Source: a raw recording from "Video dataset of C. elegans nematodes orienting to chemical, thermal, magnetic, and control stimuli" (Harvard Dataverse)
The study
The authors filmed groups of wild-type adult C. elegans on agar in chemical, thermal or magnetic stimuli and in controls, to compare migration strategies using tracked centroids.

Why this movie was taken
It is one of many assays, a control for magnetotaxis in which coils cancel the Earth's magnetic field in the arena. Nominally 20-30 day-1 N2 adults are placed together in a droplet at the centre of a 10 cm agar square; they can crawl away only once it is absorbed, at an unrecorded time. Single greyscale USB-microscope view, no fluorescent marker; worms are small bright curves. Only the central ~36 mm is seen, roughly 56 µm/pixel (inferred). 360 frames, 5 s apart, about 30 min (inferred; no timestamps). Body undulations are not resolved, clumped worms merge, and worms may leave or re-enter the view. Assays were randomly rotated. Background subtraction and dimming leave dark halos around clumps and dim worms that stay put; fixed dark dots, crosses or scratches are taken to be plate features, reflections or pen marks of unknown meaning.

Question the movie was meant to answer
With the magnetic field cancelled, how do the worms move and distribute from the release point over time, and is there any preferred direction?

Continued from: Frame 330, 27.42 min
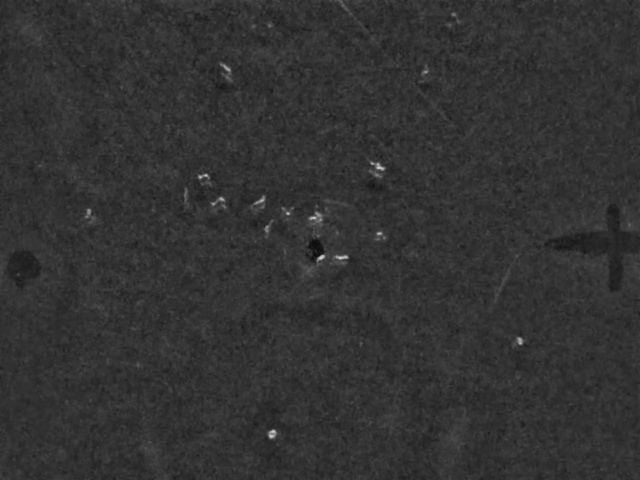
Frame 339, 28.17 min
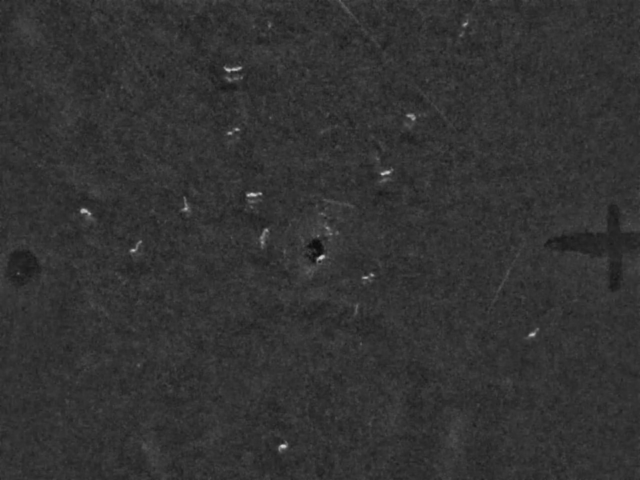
The knot at the release point has nearly disappeared, but its final exit is unclear. Its few worms stretch into a flat strand by 27.92 min, which gives way to faint broken traces by 28.17 min. No worm is seen running clear, so they may have separated there or been dimmed by background subtraction; the hooked body still does not move.

The lower worm uncurls from its ring by 27.84 min and moves about 1 mm before stalling again. That shows the curl was reversible, though one lasting several seconds could be a prolonged coil as easily as an omega turn.

Freed worms still steer independently. One left-hand worm apparently passes a neighbour and runs 5 mm outward, down and left, at about 0.12 mm per second, while another turns up and right at similar speed. The worm descending to the knot's left instead meets a neighbour and probably stays alongside it. Two worms right of the release site come close, then both turn downward, and a top-right worm descends before reversing or turning. Opposed runs again give no shared heading.

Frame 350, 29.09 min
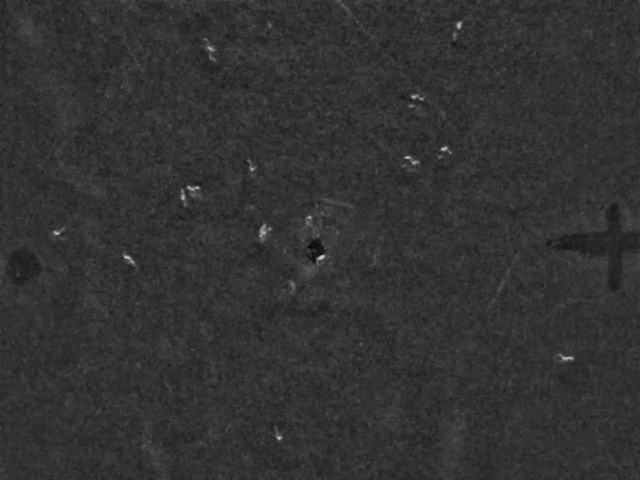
The knot had not emptied: at least two bodies reappear at its site by 28.50 min, so its fading was probably background subtraction or loosening in place. One of them leaves leftward and is clear by 28.67 min, while the other stays just above the immobile hooked body. The leaver then bends down and left and, by about 29.00 min, apparently meets the worm lingering left of the site, which looks bulkier afterwards. Another worm curves in from above at roughly 0.1 mm per second but does not reach them. Leaving the knot can thus end in a new contact within seconds.

Freed worms still loop back. One below right of the release site curves beneath it, then upward, at about 0.12 mm per second, ending within about 2.5 mm of the site. The far lower-right worm climbs until 28.50 min, then comes down, having reversed or turned. A left-hand worm travels about 3 mm left to meet a lingering neighbour. At upper right, three worms gather within about 3.5 mm after different courses, so their proximity does not show a shared heading. The lowest worm largely lingers, after about 22 minutes of dispersal that remains searching rather than directed.

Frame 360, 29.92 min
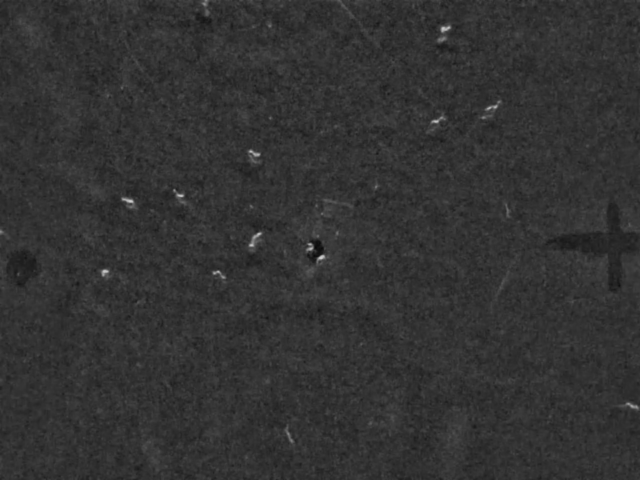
The release point now seems to hold just one clearly mobile worm, and the others continue to scatter. That worm drops about 1.5 mm into the old site by 29.25 min, then bends there beside the still immobile hooked body. Lingering without a crowd suggests local turning or residual moisture can retain a worm without clumping.

The worm that had come up toward the site instead goes down, turns by about 29.34 min, and heads left and upward at roughly 0.1 mm per second. The three worms gathered at upper right separate: one turns back and stalls, one climbs right, and one runs down and right at about 0.12 mm per second. A touching pair on the left also parts. Meanwhile worms reach the left, upper and right edges.

After about 23 minutes of dispersal, some search paths extend beyond this view. More worms remain above or left than below or right, but shared exits and unseen worms leave that lean weak; no consistent heading emerged. One assay without a field-on comparison cannot settle magnetic sensing.

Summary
Crawling *C. elegans* grip agar through a thin water film while motor neurons drive bending waves. Here the group stayed packed at the release point until about 6.25 min, changing shape, then several worms were freed between 6.75 and 7.50 min. That sudden release suggests agar absorbed the droplet that surface tension had made a trap. The remaining worms left one by one or in small bursts over some 20 minutes; the knot repeatedly loosened and regrouped (15.00-16.67, 26.34-26.92 min), probably through weak wet adhesion and local turning. By 29.92 min only one clearly mobile worm remained at the release site.

Freed worms mixed runs of roughly 0.1-0.2 mm per second with stalls, sharp course changes and brief contacts, some circling or returning to the knot and others crossing the view's edges. This resembles off-food local search, known from other work to depend on sensory and interneuron control of turning. Some longer runs appeared, but no group-wide switch to sustained dispersal; in other work single N2 worms on bare agar can hold a course for tens of minutes without any stimulus, each in its own direction (PMC3818405), so a long run alone need not mean a cue.

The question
The movie answers partly. It shows how the worms move and spread: packed at 0.00 min, partly released at 13.25 min, and scattered at 29.92 min. No consistent heading emerged. Most separate worms lay above the release point at 21.92 min, yet a downward runner was well below it by 26.34 min. In the last frame, roughly eleven of some fifteen mobile worms away from the site lie above and nine lie left. Eleven of fifteen is not far from chance even if the worms were independent (p about 0.12), and they are not: exits shared one clump that had itself shifted upward, identities were lost, and departed worms are uncounted. Measured from the shifted knot, only about eight of the fifteen lie above. Two other no-field assays, of unknown relative rotation, do not clarify it; in one, most separate worms ended below. One assay cannot exclude a small bias, nor, without a field-on comparison, show what cancelling the field changed.

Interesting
1. The knot moved roughly 2.5 mm upward between 0.00 and 21.92 min while shedding worms. Its members may have dragged one another, or a moist patch or slope may have guided it. The shift is clear, its cause unknown. Rotating or tilting plates and imaging the liquid would test this.

2. Worms regrouped after separating, although N2 usually clumps little, and in two other no-field assays a knot still sat at the release point at the end. Wet adhesion is my favoured guess, with moderate confidence; repeated chance encounters or shared attraction to the site could also contribute. Varying droplet volume and drying, and comparing N2 with *npr-1* mutants, would separate these.

3. A hooked body stayed beside the old release site from about 12.4 min to the end, while a mobile worm crossed the site freely by 25.59 min. It was left behind by the tangle and its outline changed slightly near 17.4 min as a neighbour passed, so it is probably a real worm, quiescent, injured or dead, rather than a subtraction ghost. Raw frames and a gentle touch after the assay would decide.

